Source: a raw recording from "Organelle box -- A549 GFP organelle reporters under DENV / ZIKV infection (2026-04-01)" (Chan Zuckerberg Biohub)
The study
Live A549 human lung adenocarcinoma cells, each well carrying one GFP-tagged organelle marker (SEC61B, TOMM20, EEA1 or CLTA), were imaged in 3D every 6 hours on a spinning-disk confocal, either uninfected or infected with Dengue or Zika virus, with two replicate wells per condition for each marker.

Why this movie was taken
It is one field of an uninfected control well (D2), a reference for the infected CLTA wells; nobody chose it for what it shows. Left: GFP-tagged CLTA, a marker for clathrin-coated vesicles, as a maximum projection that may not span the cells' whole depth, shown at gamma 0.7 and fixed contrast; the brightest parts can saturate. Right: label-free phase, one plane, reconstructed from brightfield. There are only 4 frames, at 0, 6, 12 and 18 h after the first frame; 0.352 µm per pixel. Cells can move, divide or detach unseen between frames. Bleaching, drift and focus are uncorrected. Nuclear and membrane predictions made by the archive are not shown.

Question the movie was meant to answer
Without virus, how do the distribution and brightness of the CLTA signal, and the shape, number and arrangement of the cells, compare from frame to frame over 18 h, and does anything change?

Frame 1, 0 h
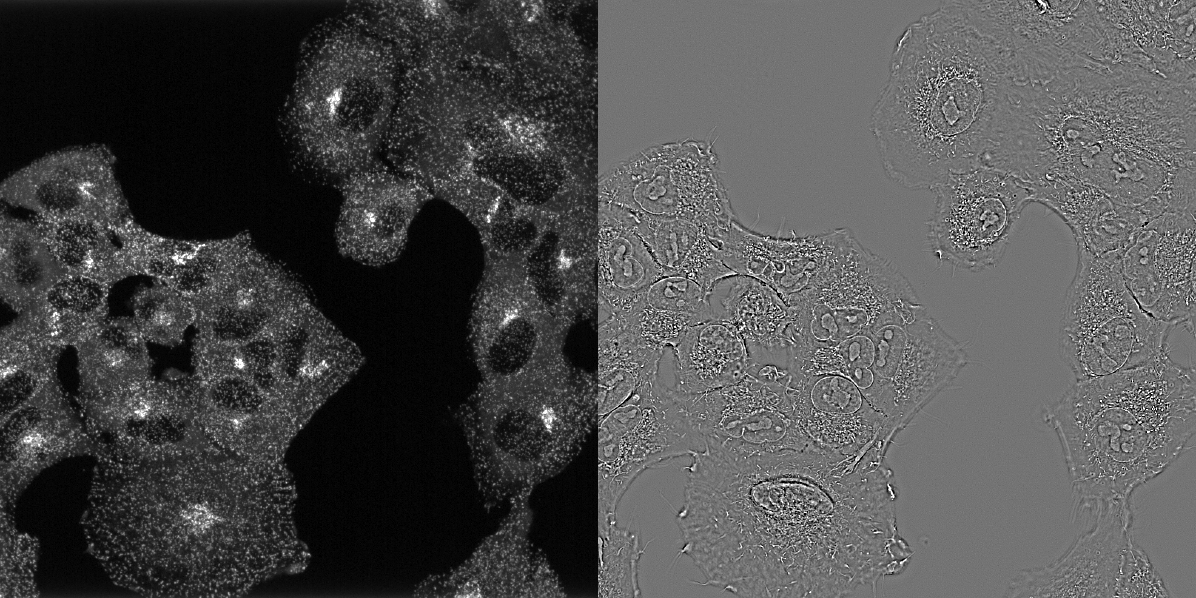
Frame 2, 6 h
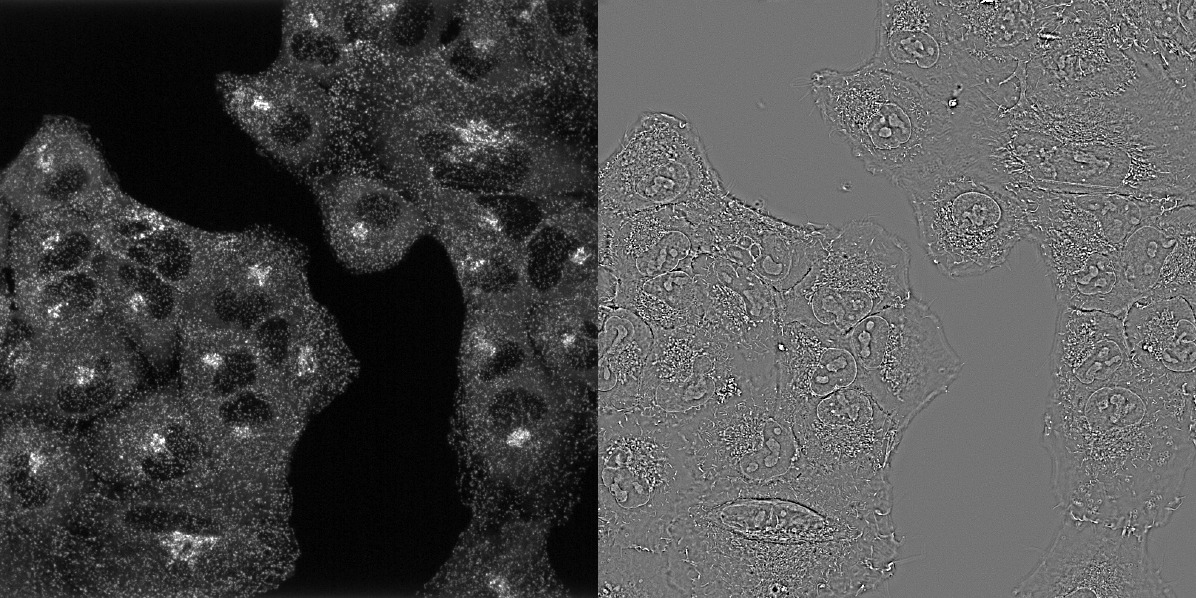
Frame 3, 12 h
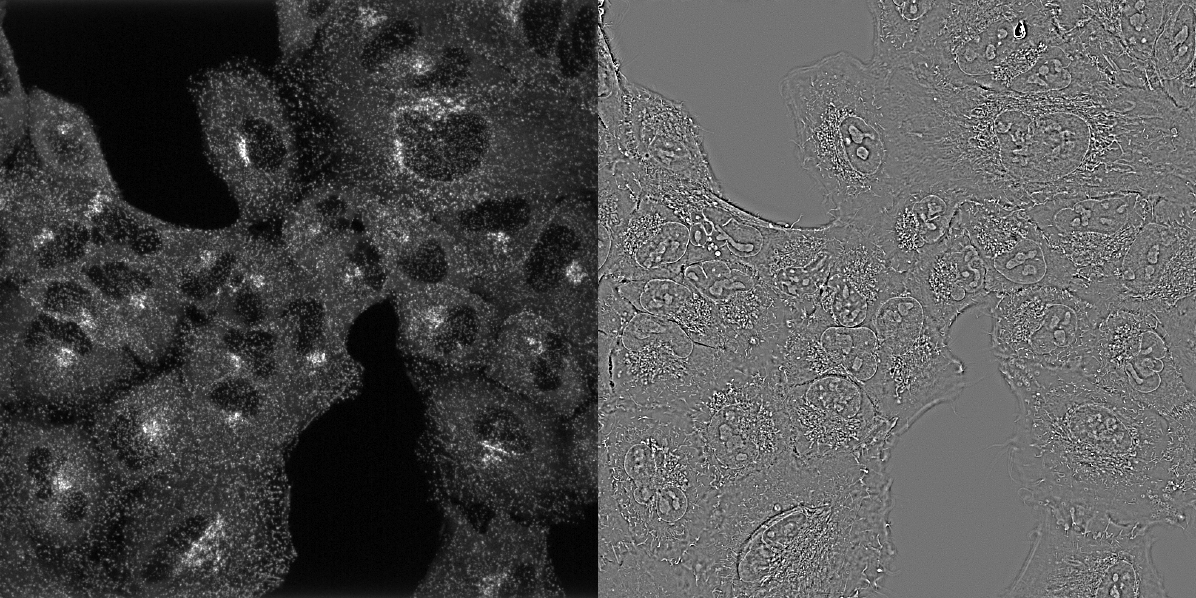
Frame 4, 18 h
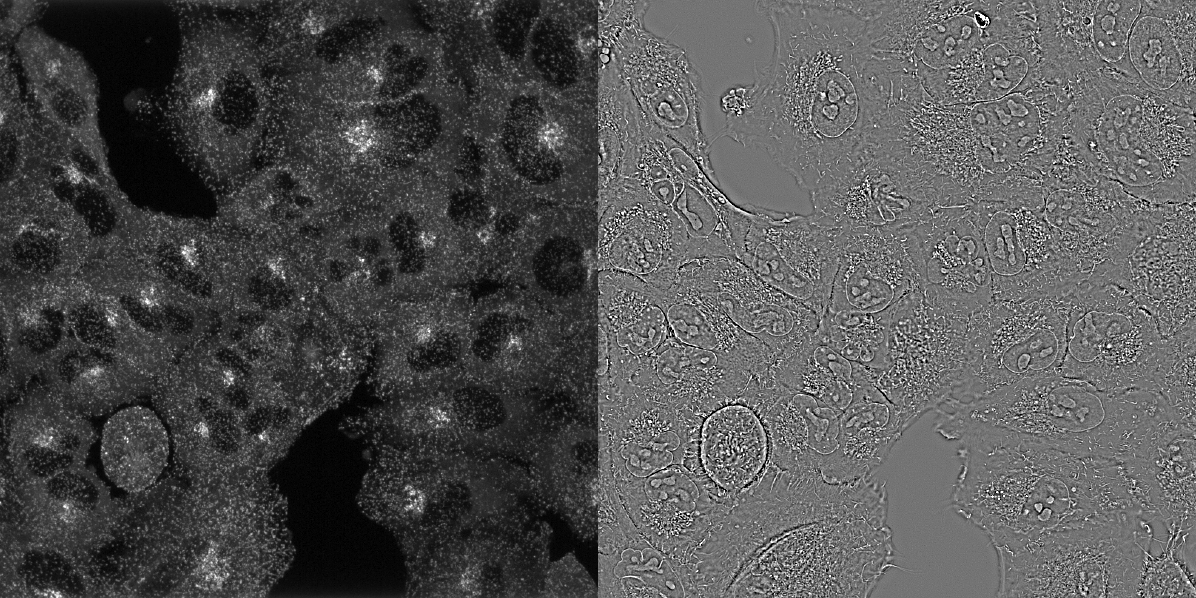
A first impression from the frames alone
Pair of cells with segmented nuclei, the lobes arranged around the CLTA cluster. Seen: at 12 h and more clearly at 18 h, two nearby cells have several small nuclear voids instead of one oval. At 18 h their CLTA clusters lie among or beside the lobes, most centrally in the lower cell, and phase shows rosette-like or bar-like structures at the same places. At 6 h a cell with one round nucleus stood near here. Inference: they may be daughters of one defective division (mitotic slippage or chromosome missegregation), with lobes arranged about a central centrosome and Golgi. Similar abnormality in both neighbours favours common origin, but lineage was not seen. This matters as a control because such nuclei in infected wells could be mistaken for viral effects.

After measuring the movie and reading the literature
Two neighbouring uninfected cells with lobed nuclei
In an uninfected lung-cancer culture, two neighbouring cells, possibly sisters, have nuclei split into lobes beside or part-way round the bright clathrin cluster; a few other cells, with and without virus, look similar, so the shape alone is not a sign of infection.

No DNA, spindle, centrosome or mitosis was imaged, so the cause is untested and the lineage is inferred from four still frames.

The lobed nuclei are real. In this uninfected A549 field both named cells (2 of 2) have folded, lobed nuclei at 12 h, and two cells nearby have separate small lobes at 18 h. Phase outlines them where GFP is dark. Darkness alone is weak evidence: lobes measured 0.25-0.62 of local signal, other nuclei 0.27-1.27. A maximum projection could fake a gap between lobes in GFP but not the phase outlines; lobes may still join outside that plane.

The arrangement was overstated. At 18 h one of two cells has lobes part-way round the CLTA cluster, a horseshoe open over 158 degrees; in the other they all lie to one side (gap 249 degrees). The cluster normally marks the Golgi and endosome region near the centrosome (established knowledge).

Are they sisters? At 6 h one cell with a smooth round nucleus stood here. Assigning both 12 h cells to it was cheapest among ten cells, and won in 84-100% of jittered runs at six of eight settings with a fuller set. It failed (43% and 0%) where arrivals were cheap and division costly. From 12 to 18 h the two tracking tests disagree, so the same cells are likely but progressive lobing is not secure. If they are sisters, mitotic slippage is the wrong name, because it yields one undivided cell. Missegregation, faulty nuclear reassembly and later deformation remain open.

The pair is not unique. By eye about 4 of some 29 nuclei in the 12 h frame are lobed, the pair included. With phase support, similar nuclei occur in 2 of 5 other movies, one uninfected (at 0 h) and one Zika; by GFP alone in 4 of 5. The remaining uninfected movie of the same well showed none clear. The counter was not specific, so no infected-against-uninfected rate is claimed. The practical point is narrow: this shape occurs without virus.

The record says nothing on nuclear shape. The nearest paper opened reports daughters' nuclei reforming as doughnuts around centrosome and Golgi after TPX2 excess; lobulated nuclei after YB-1 loss and around the centrosome in HL-60 cells are also known. What is left is one possible sister pair in untreated A549, within a short search.

I judge it an ordinary cancer-cell irregularity and a small control caveat. A DNA dye, a centrosome marker and frames every few minutes would decide the cause.

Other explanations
1. Mitotic slippage (first reader). Against: leaves one undivided cell, and here are two cells. About 0.05.
2. Missegregation or multipolar division. For: a round bud like a micronucleus at 12 h. Against: nothing specific; untested without DNA or spindle. About 0.3, overlapping the best reading.
3. Interphase deformation by centrosomal pulling or crowding. For: foreground rises 0.63 to 0.91; lobes look stronger at 18 h; HL-60 precedent. Against: many equally crowded neighbours have smooth nuclei, though not all; one lobed uninfected cell at 0 h in a sparser field. About 0.35.
4. Unrelated neighbours. For: by eye about 4 lobed nuclei among some 29 in this 12 h frame, the pair included, so coincidence is possible; the tracking result depends on the cost given to arrivals. About 0.35.
5. Projection overlay on one smooth nucleus. Against: phase outlines. About 0.05 for the pair; not excluded for single weak lobes in the upper cell.
6. Early apoptosis. Against: cells spread, no blebs. About 0.02.
7. Viral effect: the well is uninfected.

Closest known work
Nearest, opened at passages: PMC7072206. Excess TPX2 in RPE-1 gives daughters with doughnut nuclei formed at telophase, often with the centrosome and Golgi in the hole, mostly one centrosome per cell after apparently normal division, no rise in missegregation. Same: nuclei shaped about the centrosome/Golgi region. Differs: induced, another line, rings. Left as new here: one possible pair in untreated A549, cause unknown.
PMC4350100 (opened at passages): YB-1 knockdown gives lobulated G1 nuclei through faulty envelope reassembly; it says such nuclei are hardly seen except in aged cells or mobile types such as myeloid and cancer cells. Differs: knockdown.
PMC516025 (opened at passages): lobes often surround the centrosomal region in granulocytic HL-60 cells; nocodazole blocks lobulation. Differs: differentiation, interphase.
PMC8534263 (opened at passages): lobuled nuclei in MDCK without ZO-2 or cell contacts. Differs: cause.
PMC8699624 (opened, no match for nuclear-shape words): toroidal Zika viroplasm at microtubule organising centres (abstract).
PMC13761373 (not opened; abstract): nuclear blebs typically form within 12 h of mitotic exit.

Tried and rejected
Automatic void counter: marked 39-51 small voids per frame here, mostly thin cytoplasm or nuclear fragments, so no rates. Closed ring of lobes: rejected, gaps 158 and 249 degrees. Correction to my first draft: it used only two reference nuclei and called the other disks misplaced; by position only (410,350), at the nuclear edge, was, and the wider set ranges 0.27-1.27. Ten-cell tracking from 12 to 18 h did not link the lower cells; the fuller set did; both reported.

